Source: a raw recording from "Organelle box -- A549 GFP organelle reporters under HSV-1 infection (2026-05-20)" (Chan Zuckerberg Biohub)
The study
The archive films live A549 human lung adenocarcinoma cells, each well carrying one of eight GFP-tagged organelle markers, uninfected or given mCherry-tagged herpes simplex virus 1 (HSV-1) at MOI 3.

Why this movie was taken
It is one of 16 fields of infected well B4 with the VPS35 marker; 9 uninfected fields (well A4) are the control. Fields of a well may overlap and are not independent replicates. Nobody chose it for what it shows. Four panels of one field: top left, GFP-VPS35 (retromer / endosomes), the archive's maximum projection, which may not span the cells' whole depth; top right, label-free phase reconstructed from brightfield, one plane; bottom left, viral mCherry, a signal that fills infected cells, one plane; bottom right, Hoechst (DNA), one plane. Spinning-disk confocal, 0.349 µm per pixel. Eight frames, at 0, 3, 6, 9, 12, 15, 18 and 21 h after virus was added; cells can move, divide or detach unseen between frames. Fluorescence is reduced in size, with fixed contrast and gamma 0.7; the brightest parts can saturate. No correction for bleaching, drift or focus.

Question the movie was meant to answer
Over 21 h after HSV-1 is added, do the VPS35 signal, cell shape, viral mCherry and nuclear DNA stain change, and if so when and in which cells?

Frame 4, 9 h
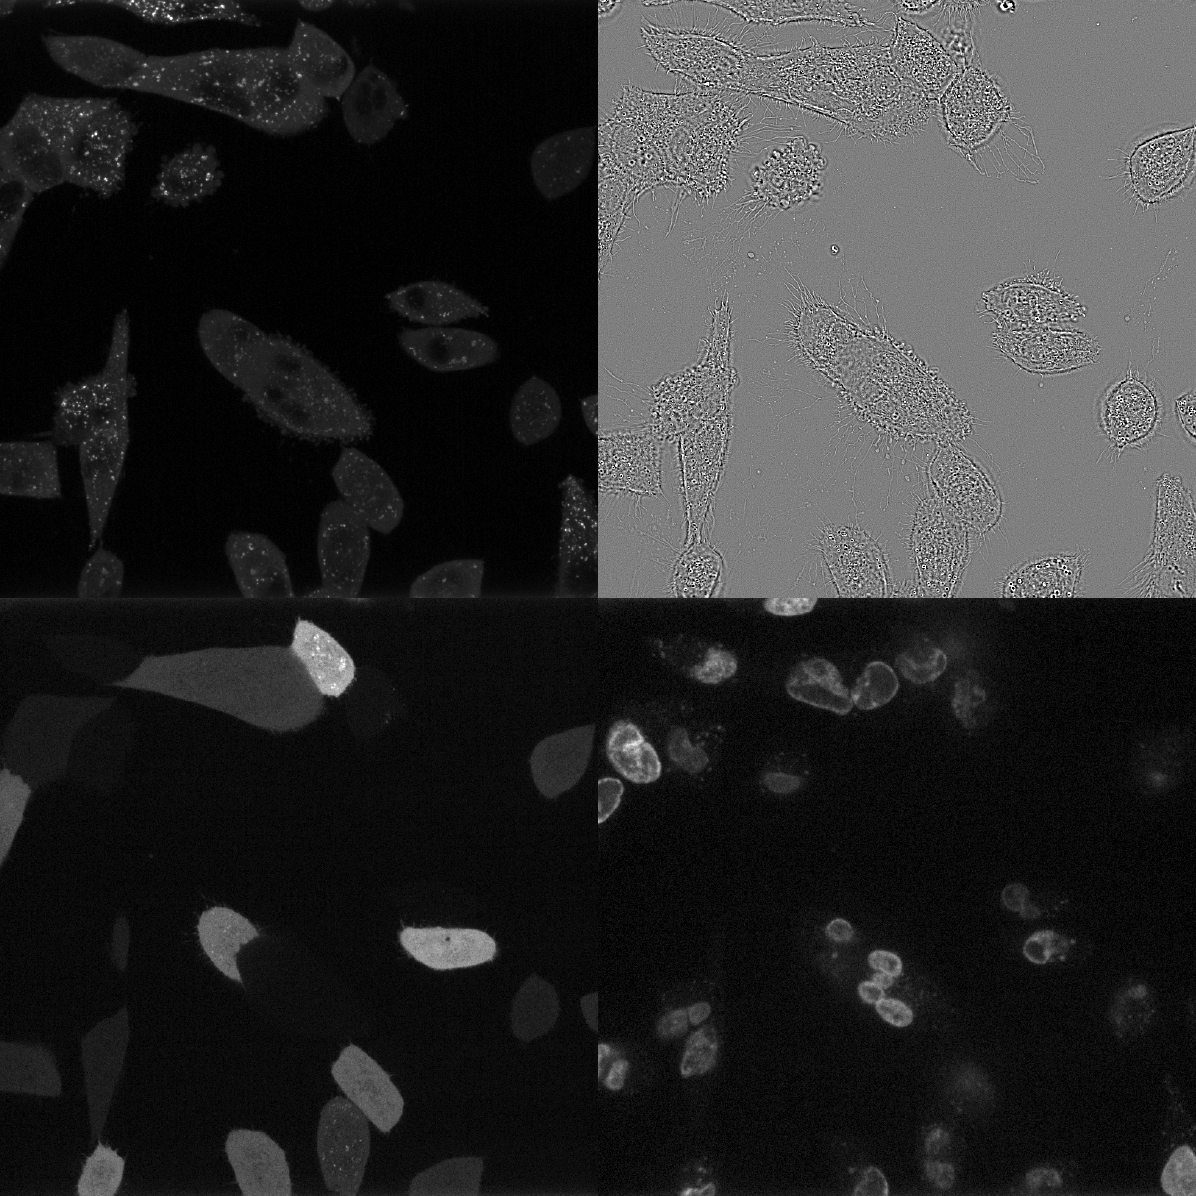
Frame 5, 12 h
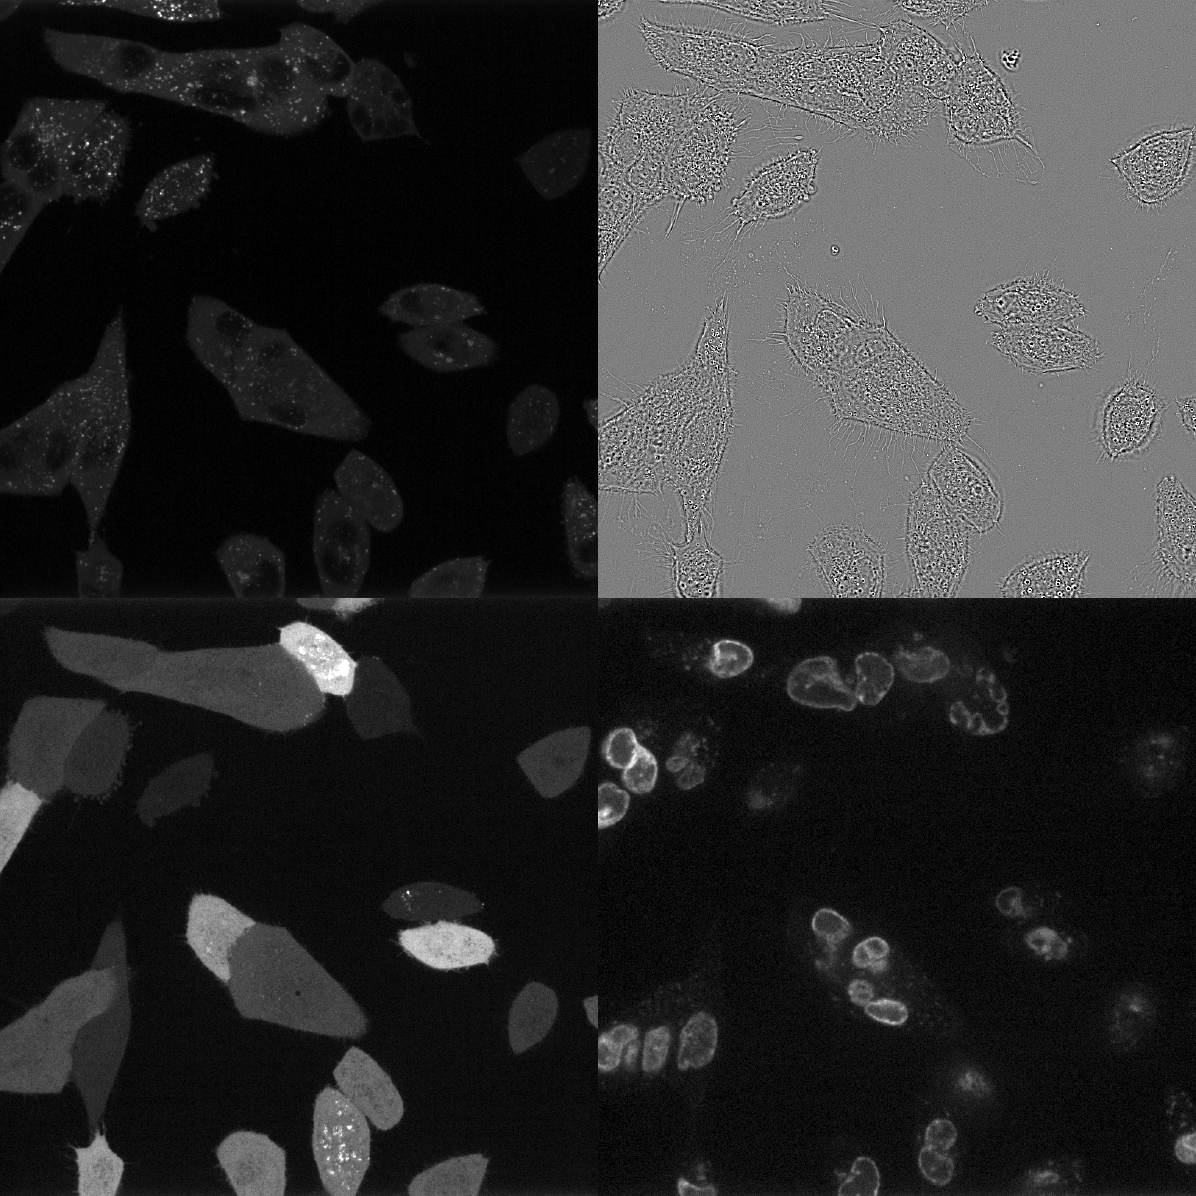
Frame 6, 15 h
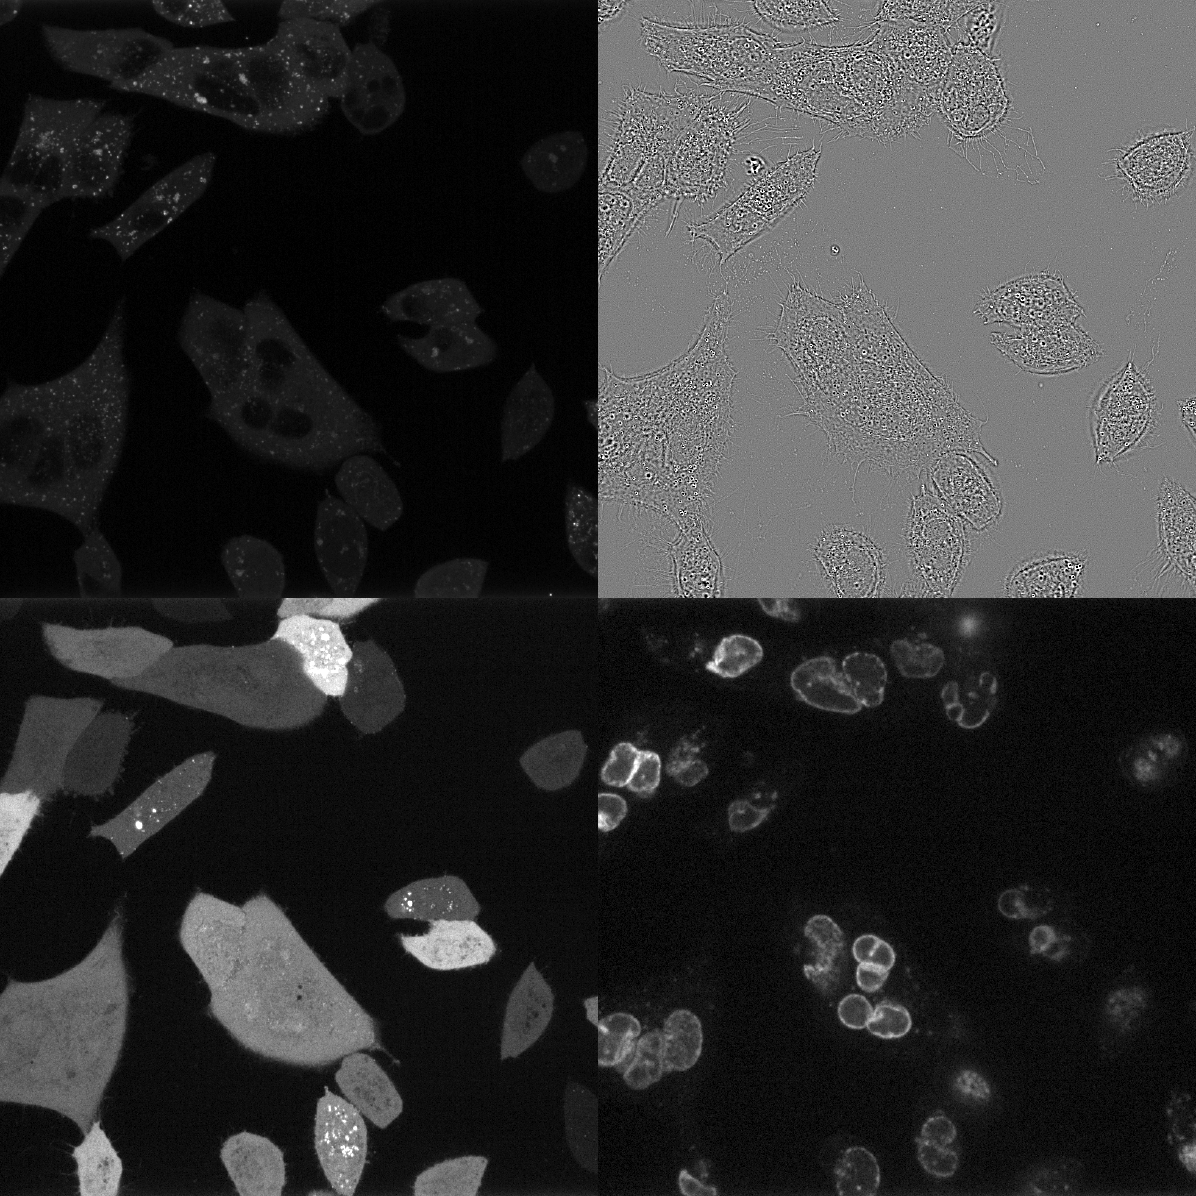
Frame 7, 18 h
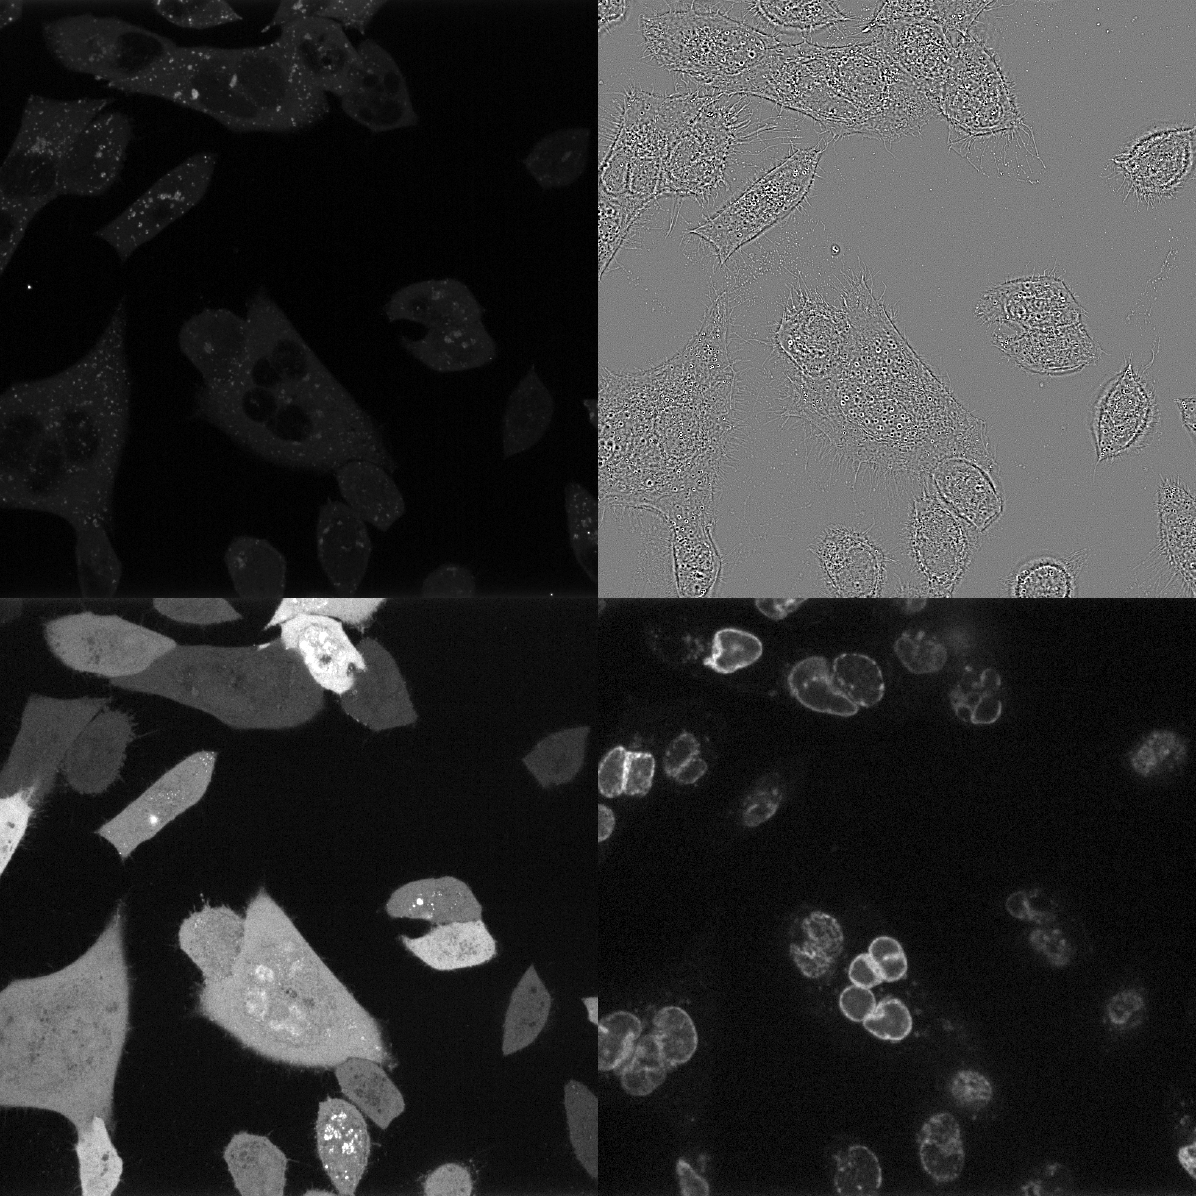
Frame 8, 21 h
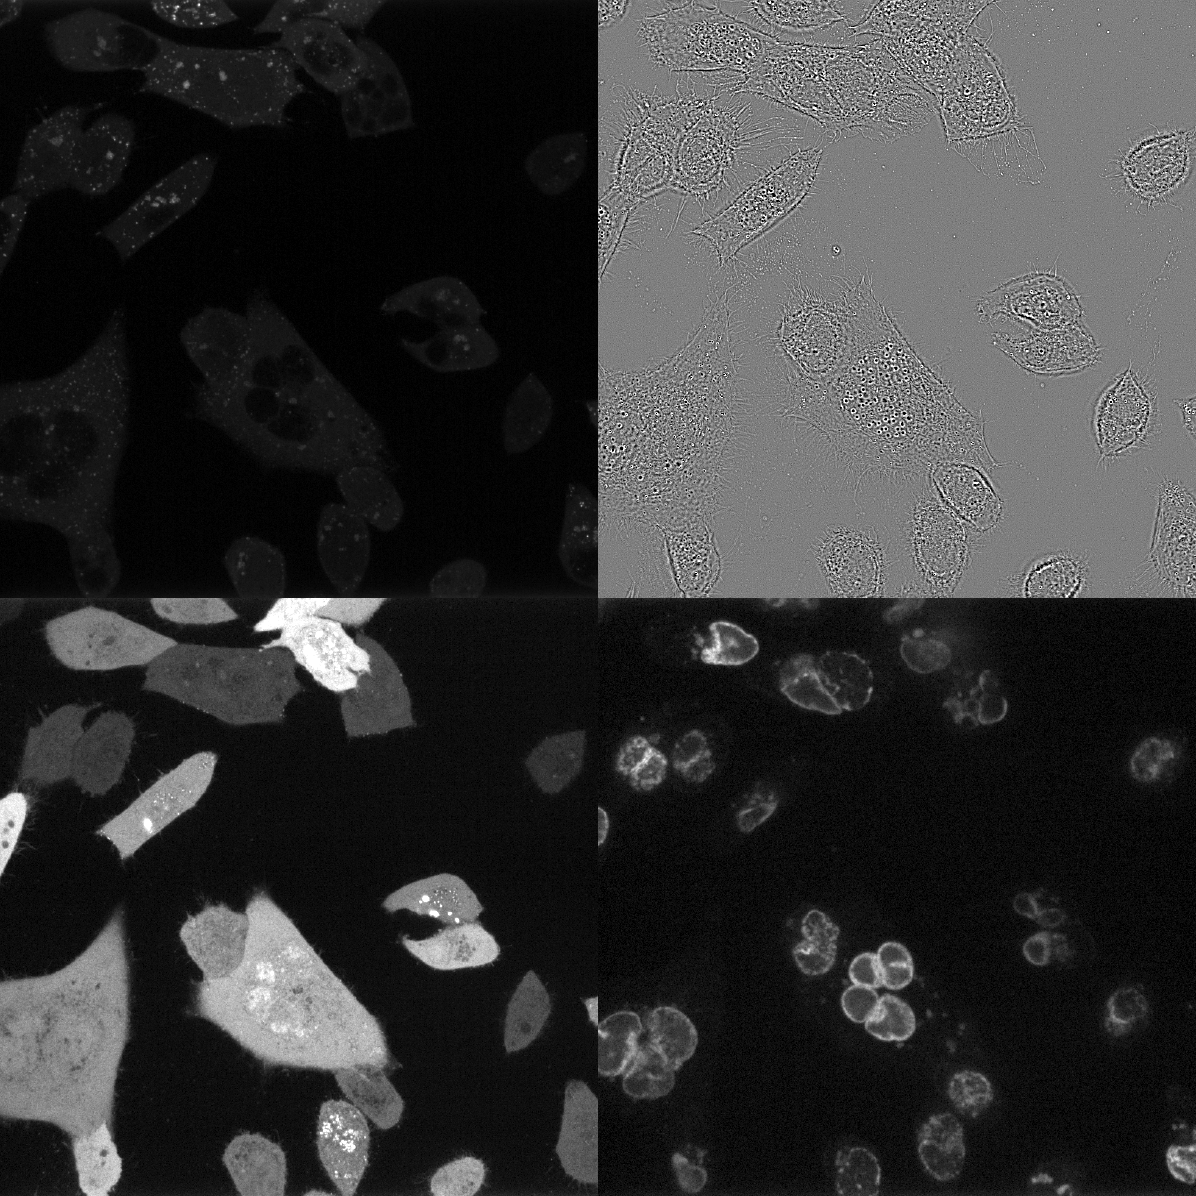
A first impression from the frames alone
Bright mCherry spots form in dim, late-expressing cells, while an early, brighter cell stays nearly spot-free. In the frames, the upper pair member shows its first small mCherry spots at 12 h, when its diffuse reporter is barely visible. By 15 h it and the detached cell have very bright spots, which multiply to 21 h. The lower pair member, positive since 3-6 h and much brighter, forms no comparable spots. Spot formation therefore does not simply follow reporter amount or time since onset. mCherry is fairly stable in acidic lysosomes (established knowledge), so the spots could be autophagic or lysosomal reporter in cells that restrict the virus, or, in the upper pair member, material taken up from its bright neighbour. The detached cell has no touching neighbour, which weakens uptake as a general explanation. The notes describe the spots but not this inverse relation.

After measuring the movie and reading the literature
Brightest viral reporter spots often overlie nuclei
In some herpes-infected lung cells the red viral reporter forms bright spots; most spot brightness falls over the nucleus in 7 of 11 cells tested, many smaller spots do not, and across 60 cells spots are not tied to dim or late-infected cells.

The first reader saw that a dim, late-expressing cell carries bright viral mCherry spots while its brighter, earlier neighbour does not, and proposed lysosomal reporter in cells that restrict the virus, or transfer between cells.

What could not be tested comes first. The record does not name the mCherry construct, mCherry is one plane, and there are no lysosome, autophagy or viral-protein stains. Cause, restriction and transfer are untested.

The pair is as described. The upper cell turns positive at 12 h with spots several-fold above its cytoplasm; the lower cell, positive from 3-6 h, stays nearly smooth. Pasting the upper cell's spots into the lower one recovers them at 15-21 h, so brightness does not hide them; at 12 h this test fails for lack of power. Spots do not steadily multiply.

The generalisation fails. In the same field one very bright, early cell and one mid-bright cell have spots at 9 h. Across 60 cells in four fields of one well, spot number is unrelated to onset (rho 0.03) or diffuse level (rho -0.05), with a detector biased towards dim cells. Fields may overlap, and a weak relation is not excluded.

Where are the spots? Spot flux is enriched over the nucleus in 7 of 11 cells, and in 5 of the 8 most heavily spotted (uncorrected P<0.05; two survive correction by flux). Four cells, including two with many small spots, show no significant enrichment. In the two named cells three quarters of the spot flux sits over 15% of the area, but by number only 5 of 13 and 4 of 17 spots are nuclear: a few bright nuclear spots and many faint cytoplasmic ones. GFP at these bright spots is near the nuclear level. Two uninfected fields have none.

So the brightest spots are probably intranuclear and virus-dependent (about 70%); a lysosomal origin remains open for small puncta. Could the imaging produce this? GFP is a maximum projection, which can blur GFP comparisons, but mCherry and Hoechst are single planes; a spot just above or below the nucleus, or a mismatch of planes, cannot be excluded. Gamma and saturation distort counts in bright cells, and 3 h sampling limits timing.

Such foci are known. The nearest paper opened, PMC3432071, reports tag-dependent nuclear capsid-protein aggregates in part of the cells; PMC6570482 describes nuclear then cytoplasmic ICP4 foci. What remains is that this reporter shows foci in a minority of cells, possibly an early branch or a stock or construct effect; the timing evidence is post hoc and informative in three cells only. Score it low.

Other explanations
1. Lysosomal or autophagic reporter: about 10% for the brightest spots; open, perhaps 30%, for small cytoplasmic puncta. For: 8 of 13 and 13 of 17 spots are non-nuclear in the two named cells. Against, for bright ones: flux over the nucleus and low GFP there. VPS35 is not a lysosome marker, so chance overlap does not exclude lysosomes. Whether cells restrict virus is untested; the named cells keep gaining diffuse reporter.
2. Uptake from the bright neighbour: about 3%. Against: nuclear position, the isolated elongated cell, other spotted cells. Transfer was not tested.
3. Spots outside the plane in the lower member: about 10%. Its nuclear ring is in the Hoechst plane, but one mCherry plane cannot exclude it.
4. Brightness masking: rejected for the lower member at 15-21 h, untestable at 12 h; it does affect other bright cells, where counts fall to 0-1 (C2; B_4_10 cells 11 and 12).
5. Spots overlying the nucleus in the optical section: about 15%; needs z-stacks.
6. Bleed-through: unlikely; no control spots, spots do not follow GFP or Hoechst consistently.

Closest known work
Nearest: PMC3432071 (opened in part). Fluorescent VP26 HSV-1 forms nuclear aggregates in only some cells (one GFP tag: 25% of nuclei at 6 h, 70% by 10 h), depending on tag and cell type. Same: nuclear, variable between cells. Differs: known capsid tag, fixed cells; here the construct is unknown and signal also fills the cell.
PMC6570482 (opened in part): ICP4-YFP goes diffuse nuclear, nuclear foci, then cytoplasmic foci; onset and level vary between cells. Same: nuclear and cytoplasmic foci, asynchronous. Differs: stage rises with reporter level there; no such relation here.
PMC8123221 (opened in part): replication compartments fuse and enlarge. Differs: ICP4 tag.
PMC5671993 (opened in part): mCherry-NLS HSV-1, onset varies by more than 3 h; foci not mentioned in passages read.
PMC2991270 (opened in part): chaperone-rich nuclear VICE domains.
PMC7948757 (opened in part): stage heterogeneity, ICP0/gC reporter.
PMC12204162: HSV-1 nuclear aggregates; not opened, abstract only.
Left as new: only that this archive's reporter shows such foci in a minority of A549 cells.

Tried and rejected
Watershed segmentation merged touching cells, replaced by seeded growing with exclusions. The threshold nuclear mask failed on B_4_10 cell 12, so nuclei were ring-traced and then hand-outlined with a random-placement null on all 8 cells with >=10 spots plus 3 others. A check used six hand-picked spotted cells and looked stronger than the wider test, so the claim was narrowed. Hoechst at foci was inconsistent, so no replication-compartment claim is made. Box statistics for the elongated cell in a check include background; checks are used.

